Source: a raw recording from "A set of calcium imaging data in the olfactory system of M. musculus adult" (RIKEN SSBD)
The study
Two-photon GCaMP imaging in living adult mice, from sensory neurons in the nose to mitral/tufted cells in the olfactory bulb. It compares activity during nasal airflow (natural breathing, artificial sniffing or continuous flow) and during odors at several dilutions.

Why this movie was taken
It is one of a series pairing guaiacol or acetophenone with continuous or periodic airflow. Here the label is read as guaiacol 1:1000 with continuous airflow in place of sniff pulses; the odor itself may be pulsed. The imaged structures are inferred to be mitral/tufted cell dendrites in glomeruli. Both panels show the same 509 x 24 µm strip, 0.66 µm per pixel. Top: GCaMP fluorescence (gray, brighter when calcium rises). Bottom: dF/F against the mean of 47-52 s, blurred by 4 µm: black no change, red, yellow, white increasing rises, blue and cyan falls. There are 207 frames, 0.106 s apart, each the mean of 3 scans, covering 47.0-68.8 s of a 76 s recording. Stimulus times are not recorded; odor onset near 54 s is inferred from other trials. There is no motion or bleaching correction, so drift can mimic change.

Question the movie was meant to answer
Does calcium signal in this strip change around the odor period under continuous airflow, and if so where, when and in which direction?

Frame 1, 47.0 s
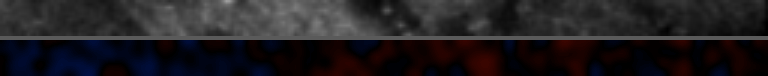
Mitral and tufted cells, the output neurons of the olfactory bulb, are probably what this strip shows: their apical dendrites branch into tufts within glomeruli, where sensory axons expressing one type of odorant receptor converge. Guaiacol binding in the nose would drive those axons to release glutamate, depolarizing the tufts and admitting calcium that GCaMP reports. Periglomerular and short-axon cells shape this drive, so a glomerulus can be excited or suppressed. Sensory neurons also respond to airflow itself, and inhalation normally packages input into sniff-locked bursts. Continuous airflow removes that rhythm, so the experiment asks what the odor does to calcium over a steady flow.

The tissue is now at rest, before the inferred odor onset. GCaMP fills a broad, finely textured patch of neuropil, probably one or more glomerular tufts, next to a darker gap with a few bright puncta and then dimmer neuropil. Resting brightness reflects indicator expression and focus as well as calcium, so the brighter patch need not be more active. dF/F is weak and mixed: slightly below baseline toward one end, slightly above in the dimmer neuropil and the nearby part of the bright patch. Spontaneous or airflow-driven activity could contribute, but noise and drift could produce the same pattern, and no glomerulus stands out as a unit.

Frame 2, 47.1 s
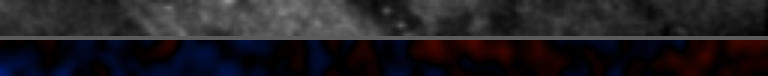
The tufts remain at rest, with no calcium event over this 0.1 s. The texture of the bright neuropil and the puncta in the dark gap are unchanged, while dF/F only reshuffles among faint values. The part of the bright patch nearest the gap, slightly above baseline a frame ago, is now mixed, and faint rises appear in the dim neuropil at the far end.

GCaMP signals usually take hundreds of milliseconds to decay, so small patches that lose their rise within one frame are more likely photon noise or slight tissue movement than calcium being cleared from dendrites. What carries over is a loose imbalance: the bright patch's outer side and the neuropil beyond it stay slightly below baseline, and the dimmer neuropil past the gap slightly above. Slow drift or weak ongoing activity could each explain that, and two frames cannot separate them. This flicker sets the level that an odor response must exceed.

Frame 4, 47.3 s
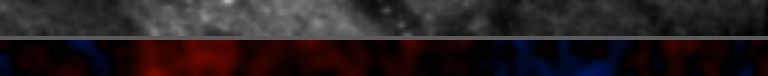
Calcium may be rising in the dendritic tufts of the outer half of the bright patch, which brightens together as a unit. This neuropil goes from slightly below baseline to weakly above it, then climbs again to about 8% over about 0.2 s. The strongest part is roughly 70 µm wide, about the size of a mouse glomerulus, and stops near the patch's outer margin; the rest of the patch rises less. The far end of the strip makes a similar, one-frame rise of about 7% at 47.2 s, so such brief coherent flickers are not special to the patch.

Building over successive frames suits a spontaneous burst of input shared by one glomerulus's tufts, or a response to the airflow, since odor is not expected for several seconds. The rise is still small, and a slight focus shift could brighten the patch too, so persistence and decay must decide. The dim neuropil past the gap has meanwhile slipped slightly below baseline, with no sign that this is inhibition. The imbalance I noted earlier has reversed, so slow drift no longer explains it well.

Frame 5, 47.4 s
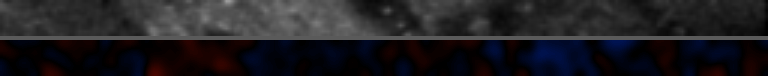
The possible calcium rise in the outer half of the bright patch has mostly collapsed within 0.1 s, from about 8% above baseline to 2%, so any shared burst of glomerular input was very brief. Only scattered weak remnants stay above baseline near the patch's outer margin, and the inner half has slipped slightly below. The quick loss does not rule calcium out: in other trials of this series, this patch loses most of each odor-driven rise within about 0.3 s, so its GCaMP signal can fall fast.

The dim neuropil past the gap also stays below baseline, over a somewhat broader area. A shared focus shift is a poor explanation for such flicker, because before odor it is coherent within each compartment and nearly independent across their borders, while the puncta hold their places to within about 0.1 µm. Brief spontaneous or airflow-driven input to a whole glomerulus is therefore possible, but so small an event cannot be proven from one passage. The resting fluctuation an odor response must exceed is larger than I judged.

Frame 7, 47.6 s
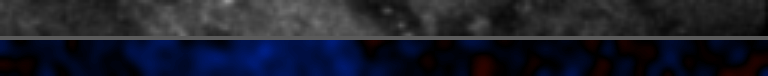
Calcium in the bright patch's tufts may now be falling as a group, since almost the whole patch, about 150 µm long, sits below baseline. The dip begins at 47.5 s, strongest in the inner half, then deepens and takes in the outer half, where the last weak rises had been. It ends sharply at the dark gap, while the dim neuropil beyond recovers toward a mixed baseline. The decline at 47.4 s therefore was not a lasting strip-wide fall.

A pause in tonic, airflow-driven input, or inhibition from periglomerular cells, could lower resting calcium this way. No odor is expected yet, so this is not evidence of odor suppression. The reference is the 47-52 s mean, so "below" means only dimmer than this patch's average over those seconds. A small focus shift remains possible, particularly as relative noise is lower in bright neuropil, making slight shared changes easier to see there. Recurrence at a breathing rhythm would be informative, though breathing also moves tissue.

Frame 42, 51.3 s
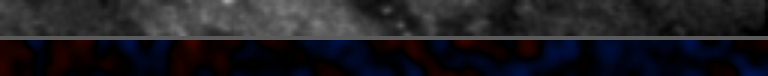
The tufts are still at rest, and the bright patch has returned close to its baseline, so the dip at 47.6 s was not the start of lasting suppression. Its texture and the gap's puncta are unchanged, with only faint mixed dF/F across the strip. That balance is partly built in, because these seconds belong to the reference.

The patch still fluctuates as a group: its inner two-thirds are slightly above baseline at 50.7 s, nearly all of it is below from 51.0 to 51.2 s, then it recovers by 51.3 s. The dim neuropil past the gap briefly rises at 50.9 s as the patch falls. This opposition is probably chance, since at rest the two compartments fluctuate independently of each other. Each one nevertheless brightens and dims largely as a whole without visible displacement, which suits brief spontaneous or airflow-driven input shared by a glomerulus's tufts better than a tilt of the focal plane. These flickers last only 0.2-0.3 s and keep no 0.6 s rhythm. A later odor response must outlast this fluctuation or clearly exceed it.

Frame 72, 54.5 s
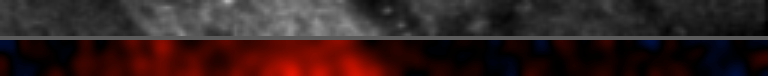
Mitral and tufted cell dendrites in the bright patch have probably begun to respond to odor, with calcium rising sharply at 54.5 s, close to the inferred onset. The patch is slightly below baseline at 53.9 s, then mixed; the faint rises at 54.3-54.4 s stay within resting flicker. Within one frame the whole patch then brightens beyond any earlier fluctuation.

The rise is strongest in roughly 80-90 µm next to the gap, about one glomerulus wide, and its edge follows the patch's slanted border. Sensory axons sharing a receptor probably release glutamate together here, opening glutamate receptors and voltage-gated calcium channels across the tufts. The weaker rise in the outer half, spilling slightly past its margin, could be a second, less driven glomerulus or out-of-focus light. This pattern does not support the outer-half unit I proposed at 47.3 s.

Neuropil past the gap stays near baseline and the puncta hold position, arguing against strip-wide motion. Persistence remains to be tested.

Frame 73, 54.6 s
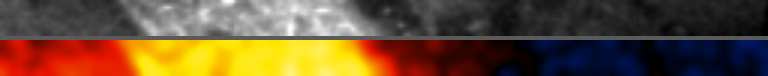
Odor-driven input has now probably recruited dendritic tufts across the whole bright patch: calcium climbs steeply within 0.1 s, far beyond any resting fluctuation. The inner part led at 54.5 s, but the outer half has caught up, so I no longer read it as weakly driven. The patch is about 160 µm long, so it could be one large glomerulus or two neighbours activated almost together. Fine strands brighten in place, as expected of calcium entering existing dendrites rather than a focus shift.

Neuropil beyond the outer margin also rises, more weakly and with a sharp step at the border, over about 85 µm. On the gap side the rise fades within roughly 50 µm. This asymmetry hints at real activity in the outer neuropil, perhaps another glomerulus, although out-of-focus light would count heavily against its dim baseline. The far neuropil dips slightly, within resting flicker, so lateral inhibition remains only a possibility.

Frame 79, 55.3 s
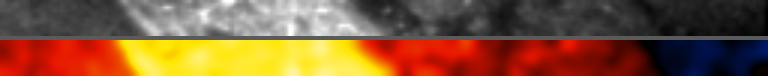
Odor-driven input now appears to arrive in bursts that reach different glomeruli at different times. Calcium in the bright patch's tufts peaks at 54.7-54.8 s, more than doubling its fluorescence, falls steeply by 55.1 s but stays above baseline, then jumps again across the whole patch at 55.3 s. The two bursts are about 0.6 s apart.

Two compartments past the gap join later: a rounded tuft about 50 µm wide and a neuropil region of roughly 100 µm. They start rising at 54.7 s, peak near 54.9-55.1 s, and are still falling as the patch reactivates. This lag and their distinct outlines argue against spillover or one shared focus shift. Their receptors may be less sensitive, or local inhibition may delay their output neurons.

The farthest end does the opposite: it drops about 8% below baseline at 54.7-54.8 s, clearly beyond its resting flicker, and returns to rest by 55.1 s. Lateral inhibition or a pause in its tonic input could do this. Acetophenone trials on the same strip show an even deeper dip although the patch is dimmer, so a shadow of the bright patch is unlikely. Repeat trials place the bursts at nearly the same times, so pulses of odor are a likelier pacemaker than the animal's breathing.

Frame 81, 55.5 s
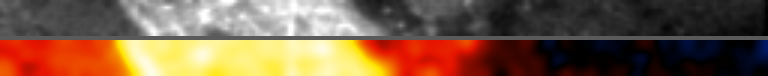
The glomeruli in this strip are now in opposite phases: tufts in the bright patch complete a second calcium rise while the broad neuropil past the gap finishes its first decay. The patch climbs further to 55.4 s, then levels off at 55.5 s, so most of the entry took only about 0.2 s, probably a synchronous volley of sensory input. Strands along its outer border brighten with the rest, and the outer neuropil rises modestly alongside, again through activity of its own or scattered light.

The roughly 100 µm region falls from a moderate rise to about baseline by 55.5 s. Ended input and calcium extrusion could explain this; inhibition could hasten it but is not needed, because the region does not drop clearly below rest. The rounded tuft nearer the gap stays raised, so these two late compartments, which rose together, now differ in decay. If the lag repeats, both should climb within the next few frames.

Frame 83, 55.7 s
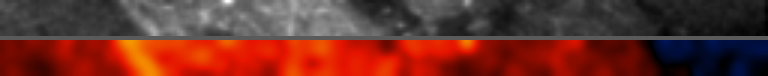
The late compartments past the gap are being driven again as the bright patch's second burst ends, so the delayed sequence has now repeated. Calcium in the roughly 100 µm neuropil climbs from baseline through 55.6 and 55.7 s, starting about 0.3 s after the patch's jump, against about 0.2 s in the first cycle. The rounded tuft rises modestly on top of its residual signal, from about 21% at 55.4 s to 31% at 55.6 s, while the patch is already falling. My prediction therefore holds for both compartments, although each second rise is well below its first. The neuropil's far border is sharp, with slightly below-baseline neuropil beyond, which suits one glomerulus's tufts receiving shared input; inhibition of that far end is still unproven.

The patch loses most of its rise within 0.2 s, as input probably stops and dendrites clear calcium, while strands along its outer border stay higher. Nothing suggests that movement creates this fall: the puncta in the gap hold both position and sharpness, and repeat trials show a similar decay.

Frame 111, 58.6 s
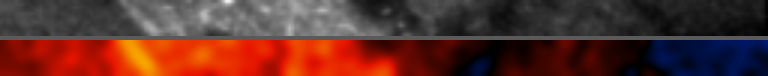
The odor response has become selective: tufts in the bright patch still fire full rhythmic bursts, while the late compartments past the gap have adapted to small ripples. Since 55.7 s the patch has peaked about every 0.6 s with only a slight decline. In the latest cycle its calcium climbs from a weak but still raised trough at 58.1 s to a strong peak at 58.4 s, then falls by 58.6 s to about its 55.7 s level. Repeat trials keep this schedule within about 0.1 s, and no such rhythm precedes the odor, so externally timed odor pulses are the likeliest pacemaker. In rats, continuous airflow alone did not impose a slow rhythm on the bulb [PMC3027679]. The outer neuropil swings with the patch, more weakly.

The rounded tuft is now only slightly above rest. The broad late neuropil still cycles, dipping about 6% below rest at the patch's peak and rising about 6% above it as the patch falls, so the delayed alternation I described at 55.5 s survives at a quarter or less of its first size. Receptor adaptation or growing periglomerular inhibition could explain the loss. The far end stays below rest throughout, usually deepest near the patch's peaks, which favours pulsed suppression over drift alone.

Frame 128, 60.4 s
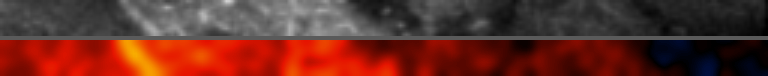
The bright patch's output-neuron tufts still receive strong rhythmic input almost 6 s after the first response, so repeated bursts have not exhausted them. Calcium falls to a weak trough at 59.9 s, climbs across the whole patch to a peak at 60.2 s, then drops to a modest rise by 60.4 s, again about 0.6 s per cycle. Peaks have slipped only from about 128% to 109% over ten bursts. The fall is spread over two frames in nearly equal steps, much as after earlier bursts, so it needs no help from tissue movement. Border strands stay raised even in the trough, perhaps because their calcium clears more slowly.

The outer neuropil remains raised when the patch nearly empties, which favours activity of its own over scattered light alone. Past the gap, the broad late neuropil and the far end dip together near the patch's peak. The far end then only returns to rest, whereas the late neuropil rises to about 12% above it by 60.4 s, its usual delayed pulse. The dips could be widespread inhibition; the rise that follows belongs to the late glomerulus alone.

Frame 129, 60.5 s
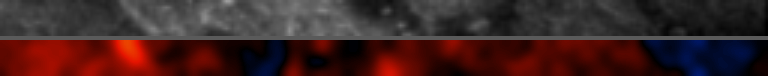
The bright patch's tufts have nearly emptied between bursts, with calcium falling to about resting level within 0.1 s and a small area mid-patch slightly below it. The decline at 60.4 s was therefore only part of the fall, and this trough is deeper than the one at 59.9 s. Sensory drive has probably paused, letting dendrites clear calcium. The gap's puncta show no displacement or loss of sharpness, so movement need not have exaggerated the swing.

The outer neuropil now stays more raised than most of the patch, which strengthens the case for its own activity, since scattered light should fade with its source. The border strands also remain raised, though less than before.

Past the gap, the broad late neuropil keeps a weak rise, the tail of its delayed pulse, while the far end dips further, with a fairly sharp border between them. The two compartments therefore do not share one uniform signal; local inhibition or drift at the far end remains possible.

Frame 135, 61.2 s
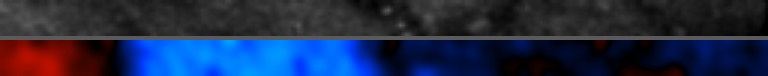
The bright patch's tufts have entered a strong post-burst suppression. Their calcium falls through rest across the whole patch by 60.7 s, keeps dropting in ever smaller steps, and reaches its lowest level, about 32% below rest, at 61.1-61.2 s. No burst comes at the next 0.6 s beat, so 60.5 s was the start of this fall, not a trough between bursts.

To fall this far below rest, the tufts must have held calcium beforehand, probably from spontaneous or airflow-driven firing. The patch now dims almost to its neighbours' level, suggesting that activity supplied part of its resting brightness. Odor offset could leave sensory axons adapted or silent, while periglomerular inhibition could quiet the tufts further; the frames cannot separate these. In other mice, mitral/tufted suppression often came with reduced glutamate input [PMC8059884], which favours lost drive.

Steady puncta and the glomerulus-like borders argue against a focus shift. The outer neuropil loses most of its burst signal by 61.0 s, then its outermost 50 µm jumps back to about 18% at 61.2 s while the patch is at its lowest. That later rise must be its own activity, perhaps a glomerulus excited after odor ends. Past the gap, the late neuropil settles near rest.

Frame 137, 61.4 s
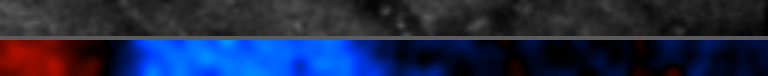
Tufts in the bright patch remain suppressed and do not fire at a second expected 0.6 s beat: their calcium stays about 30% below rest at 61.4 s, about 1.2 s after the last peak. The low has become only marginally shallower, too little yet to call recovery. Rhythmic drive has stopped, leaving even baseline firing reduced, through silent sensory axons, periglomerular inhibition or both.

This quiet also bears on what paced the bursts. The patch shows no 0.6 s swing here, as it showed none before odor, so the rhythm belongs to the odor period and not to steady breathing or tissue movement. In periodic-airflow trials of the same strip, the patch keeps a 0.6 s swing before and after odor; its absence here fits truly continuous airflow and a train of odor pulses that has ended.

The outermost neuropil stays raised at about 16%, its small variations within flicker, so the suppression remains confined mainly to the patch. Past the gap, the neuropil drifts from slightly below rest to nearly mixed, which is no evidence of a rebound or lasting inhibition there.

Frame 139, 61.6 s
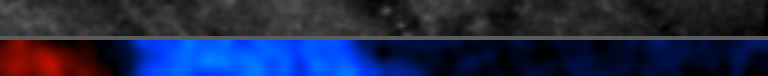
Calcium in the bright patch's tufts stays far below rest, but it has begun a slow recovery: the deficit has shrunk from about 32% at 61.2 s to 28-29% by 61.6 s. Each frame's gain is within flicker, yet the trend continues the slight lift seen at 61.4 s. Calcium entry is probably returning little by little as sensory axons regain release, periglomerular inhibition fades, or both, since the clearing of the last burst ended about 0.4 s ago.

The low still follows the patch's slanted border beside the gap, while the outermost neuropil beyond the opposite margin stays raised. Such opposite states in nearby compartments suit glomerulus-specific control better than a change in odor or airflow affecting all tufts alike. Past the gap, the faint mixed rises at 61.5 s give way to values slightly below rest by 61.6 s, within flicker and no evidence that suppression is spreading.

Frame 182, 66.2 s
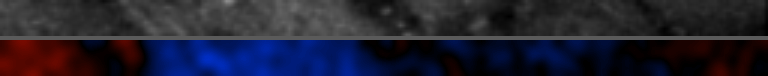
Tufts in the bright patch have regained most of their resting calcium but have not fully recovered. The deep low shrank quickly at first, from about 29% below rest at 61.6 s to about 14% by 64.0 s, then hardly changed, standing near 12% at 66.2 s. The patch again stands out from its neighbours. Bleaching alone cannot explain a low that reverses. Recovery over about two seconds probably reflects sensory axons regaining spontaneous or airflow-driven release, fading inhibition, or both.

The return is uneven: a spot in the outer half stays lowest through most of 65.5-66.2 s, while inner neuropil is mostly closer to rest. The patch comes nearest baseline at 65.9 s and dips slightly again, but this is close to flicker and no odor-sized burst appears.

The outermost neuropil remains raised at 10-20%, with faint rises now reaching nearer the patch's margin; prolonged activity or drift could sustain it. Past the gap, the late neuropil is near rest. The far end rises briefly to about 9% near 64.9 s and is slightly raised at 66.2 s, so steady downward drift explains its earlier dip less well.

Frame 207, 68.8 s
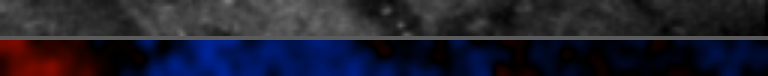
Tufts in the bright patch have almost stopped recovering: their calcium is only slightly nearer rest than at 66.2 s, and this gain is no larger than the current fluctuation. The patch comes to about 7% below rest at 68.3 s, dips to about 15% below by 68.5-68.6 s in both halves, then returns to 9% below by 68.8 s. This weak swing, lasting about 0.5 s, resembles the pre-odor fluctuations and could be brief spontaneous or airflow-driven input shared by its tufts. It is far smaller than the odor bursts.

The residual low could be lingering adaptation or inhibition, but bleaching or drift could now also produce it. The outermost neuropil fades almost to rest at 68.1 s and is again weakly raised by 68.8 s, so its prolonged signal is waning. Past the gap, signals remain near rest, with the far end now slightly below, so its earlier mixed rises did not last. Overall, the strip's clearest response is a train of ten bursts in the bright patch followed by deep, incompletely reversed suppression, with delayed, quickly adapting excitation past the gap.

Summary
Mitral and tufted cells receive odor input through dendritic tufts in glomeruli, where sensory axons sharing one receptor type converge, and GCaMP reports the resulting calcium. From 47.0 to 54.4 s the tufts, inferred rather than identified, showed only weak, reversing fluctuations. These were shared within each compartment but nearly independent between compartments, as brief local input would be. At 54.5 s calcium rose sharply in the bright patch, probably one or two glomeruli. It then pulsed ten times, every 0.6 s, until 60.2 s, its peaks slipping only from about 128% to 109%.

Two compartments past the gap peaked 0.2-0.3 s after the patch. They adapted quickly, but the broad one kept a small delayed pulse through the last cycle. The far end dipped by up to about 8%, mostly near the patch's peaks. Neuropil beyond the patch's outer margin rose with each burst. After 60.5 s bursting stopped, and by 61.2 s the patch had sunk 32% below rest. It recovered to about 14% below by 64.0 s, then slowed, still 9% below at 68.8 s.

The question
Yes, within this trial. Calcium changes around the inferred odor period, in both directions. Excitation is strongest in the bright patch from 54.5 to about 60.5 s (54.6, 55.5 and 60.2 s show it well). It is weaker in the outer neuropil, and delayed past the gap (54.9-55.7 s). Suppression follows in the patch from about 60.7 s (61.2 s), and the outermost neuropil rises afresh at 61.2 s.

A repeat trial shows the same onset, bursts and suppression. The rhythm is confined to the odor period; in periodic-airflow trials the patch swings at 0.6 s before odor as well. This points to continuous airflow carrying timed odor pulses, not breathing or an internal rhythm, although stimulus times were not recorded and there is no odor-free control. Movement does not explain the changes: the gap's puncta shift by less than 0.1 µm.

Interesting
1. The patch falls below its pre-odor level after the bursts. Its tufts probably hold calcium at rest from spontaneous or airflow-driven activity, which then shuts off. The drop is firm, recurring in all six trials compared; its cause is not. In other mice, mitral/tufted suppression often accompanied reduced glutamate input [PMC8059884]. Imaging glutamate or sensory terminals alongside the tufts, with GABA receptors blocked in the bulb, would separate lost input from inhibition.

2. Neighbouring compartments differ in timing: those past the gap lag and adapt, while the patch keeps bursting. In the broad late neuropil the lag recurs in every cycle and in all six trials, so confidence is high. Lower receptor sensitivity, adaptation or growing inhibition could do this. A concentration series should shorten the lag if sensitivity sets it; inhibitory blockers would test the fading.

3. The outermost 50 µm nearly returns to rest at 61.0 s, then rises to about 18% while the patch is silent, and wanes by 68 s. It may hold a glomerulus excited after odor. A repeat trial also shows a raised signal after odor there, so scattered light is excluded, but slow drift could sustain the late part. Motion-corrected repeats with blank trials would test this.

